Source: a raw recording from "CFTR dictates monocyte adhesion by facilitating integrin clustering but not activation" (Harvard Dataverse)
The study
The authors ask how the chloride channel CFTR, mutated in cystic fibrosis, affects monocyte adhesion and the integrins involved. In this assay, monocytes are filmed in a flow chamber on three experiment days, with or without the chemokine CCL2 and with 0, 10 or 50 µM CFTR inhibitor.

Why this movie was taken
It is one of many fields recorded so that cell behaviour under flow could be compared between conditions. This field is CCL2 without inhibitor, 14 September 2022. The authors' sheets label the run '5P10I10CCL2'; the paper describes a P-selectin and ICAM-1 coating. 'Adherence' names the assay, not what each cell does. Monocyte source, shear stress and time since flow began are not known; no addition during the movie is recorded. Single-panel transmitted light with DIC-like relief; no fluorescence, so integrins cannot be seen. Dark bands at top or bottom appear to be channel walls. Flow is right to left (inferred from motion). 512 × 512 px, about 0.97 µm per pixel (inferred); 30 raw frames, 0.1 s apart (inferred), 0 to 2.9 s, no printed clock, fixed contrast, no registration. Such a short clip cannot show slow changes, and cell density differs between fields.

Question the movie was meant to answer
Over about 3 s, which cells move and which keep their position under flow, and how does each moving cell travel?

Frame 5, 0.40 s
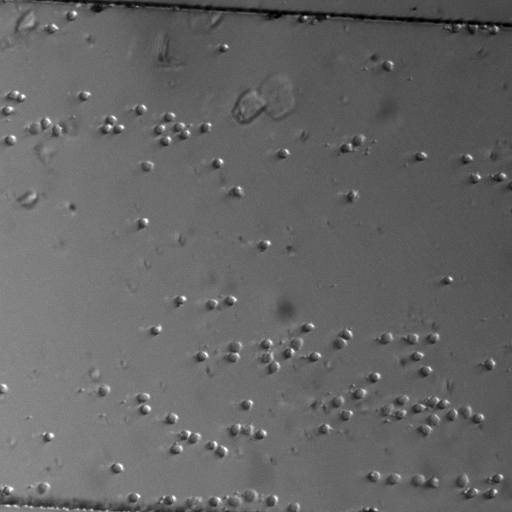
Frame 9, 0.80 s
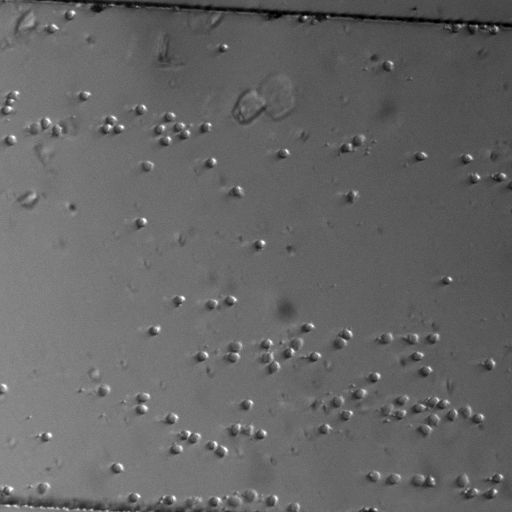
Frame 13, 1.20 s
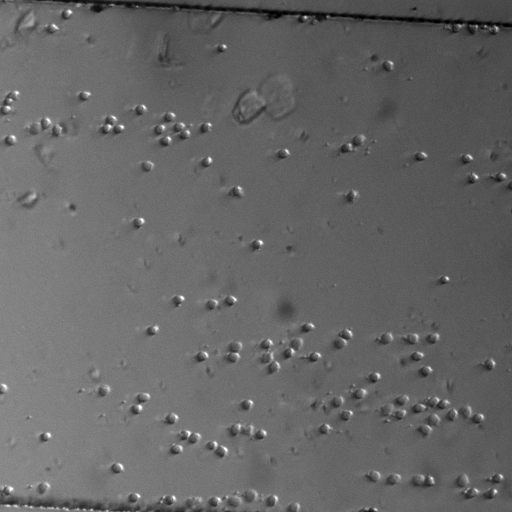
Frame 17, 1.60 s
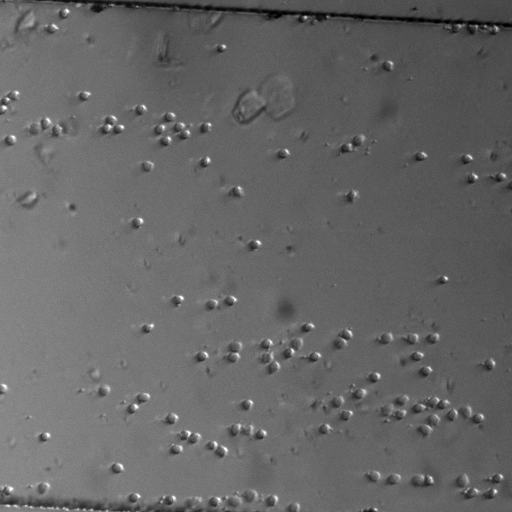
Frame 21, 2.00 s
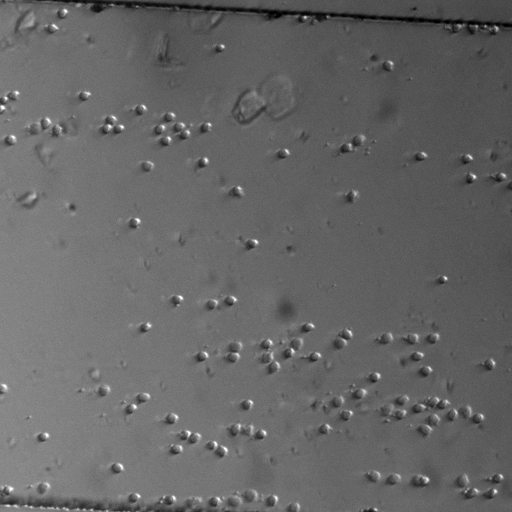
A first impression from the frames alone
A surface bump on a creeping monocyte may show that it rolls. Seen: a tiny dark feature sits at the flank of this cell from about 0.4 s and appears to shift toward the downstream side by about 2.4 to 2.9 s, while the cell advances roughly 6 to 7 µm. Known: during rolling, features on the upper half of a cell move downstream relative to its centre. Inference: this may be natural evidence for rolling, which the notes left unresolved. The feature is only a pixel or two across, so confidence is low.

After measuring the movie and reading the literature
Bump on creeping monocyte lags, then swings forward
In one slowly creeping white blood cell, a small bump on its side lagged behind and then appeared to swing forward faster than simple rolling would easily explain, but a simulated rolling cell could roughly imitate this, so the bump proves neither rolling nor a loose appendage.

What decides between rolling and a loose appendage is the rotation of the cell body, and that test cannot be run: the body is smooth and unlabelled. A second test, simulated rolling with the same tracker, partly went against my first reading. The conclusion is therefore limited to what one cell shows.

Seen: in 1 cell, a bump on the flank is visible from the first frame, far above noise, in a field without drift. It lags about 2 px toward the upstream side while the cell moves ahead, holds its place, and from about frame 20 swings downstream to about 9 px ahead of the bright cap. The cell travels 6.6 px, about 6.4 µm. So the reader's shift is real, though it begins and ends downstream.

Untested: why. Lag, turn and forward is the order that a point carried round a rolling cell would follow. But the dark side of the bump reaches 3.95 times the cell's speed relative to it, against an estimated rigid limit of about 1.6. The bright side gives only about 2. Could projection and relief imaging have produced this? Partly. When a bump crosses the cell's own dark edge, the tracked minimum can jump. In simulated rigid rolling 41 of 21,600 settings gave ratios of 3 or more, and the best resembled the measured track, though none fitted better than 0.5 px rms against noise near 0.1 px. A fixed offset misses by 1.31 px. The simulation is crude, so rolling remains possible (about 28%). I still slightly favour a short protrusion or attached particle that drags and is swept forward (about 45%); spin about a bond is another option. Against my choice, the cell shows no jump when the bump would come free.

Across six movies, surroundings change in 71 of 129 isolated moving cells and 8 of 106 held cells. This agrees with features on moving cells shifting, but the index also catches passing debris, only 1 of 4 movers met it in one CCL2 field, and the complete sequence was established in no other movie. Two other cells in this movie have features at rolling-compatible speeds and would suit the reader's question better.

The source paper could not be opened; its record and abstract are silent on this. The nearest opened work describes neutrophil pseudopods that drag and flip; tether-to-sling swings and label-free rotation tracking are also known. What remains is one modest monocyte example. Faster, higher-magnification imaging with sparse membrane dye and a platelet marker would settle it.

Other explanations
1. Rigid rolling carries the bump (the reader's reading), about 28%. For: order lag, turn, forward; f1-6 ratio 0.64; simulated rolling imitates the pattern in a narrow range of bump sizes and positions. Against: even the best simulated or fitted tracks miss by about five times the tracking noise; the simulation is a crude sphere with a spherical bump, so a misfit of this size does not exclude it.

2. Cell twists or spins about a short bond faster than it travels, about 15%. For: body rotation is invisible on a smooth cell. Against: no change in body image or cell speed in f21-27. Not testable here.

3. Two features exchanging, or DIC contrast changing with height, about 10%. For: the largest step (f24-25) may include the dark minimum switching edges. Against: dark track near-continuous in the kymograph; bright side accelerates before the step.

4. Substrate debris, about 1%. Against: the bump moves 2.6-3.0 px in f1-20 and later overtakes the cell.

5. Drift, noise, splicing, <1%.

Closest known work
PMC4474963 (opened in passages), nearest: simulated and in vivo neutrophils on P-selectin whose pseudopod contacts, drags and flips, with the body swinging round. Same: drag then flip of a projection under flow. Differs: neutrophils, long pseudopods, high shear.

PMC4928115 (opened in passages): rear tethers of rolling neutrophils become front slings in <100 ms, with a forward microjump when a tether breaks. Differs: tethers 2-30 µm, fluorescence, high shear, jump present.

PMC5349612 (opened in passages): label-free rotation of rolling HL-60 cells on P-selectin from intracellular dark-field spots. Same aim as the reader's; differs in having many spots through whole turns.

PMC8230032 (opened in passages): review; slings swing rear to front; THP-1 cells form tethers.

PMC3656870 (abstract only): THP-1 tethers with MCP-1.

What is left as new: one monocyte with a short bump that lags then swings without a detectable jump; neither a new structure nor a new mechanism is shown.

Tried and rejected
- My first claim that the swing's speed rules out rigid rolling: weakened. Simulated rolling with the same tracker exceeded the limit in 41 of 21,600 settings; a first coarse simulation peaked at 5.2 with median 0.42. A check used the wrong relief sign and is discarded.
- Substrate-fixed debris and fixed offset: rejected.
- Same behaviour on held cells: 1/28 in the main movie by the loose index, but 8/106 overall, so not strictly absent.
- 351,286 in NA f8: reads as debris left behind.
- Faint spots downstream of many cells: look like optical ghosts, ignored.
- Forward microjump at the swing: none.
- Two other cells in the main movie fit rolling speeds: 53,435 (blob moving out over the front f4-10, gone by f11; relative speed about 1.3 times cell speed in f5-8) and 147,220 (flank spot lagging by about 2.5 px over f9-27, ratio about 0.4). Compatible, not proof.

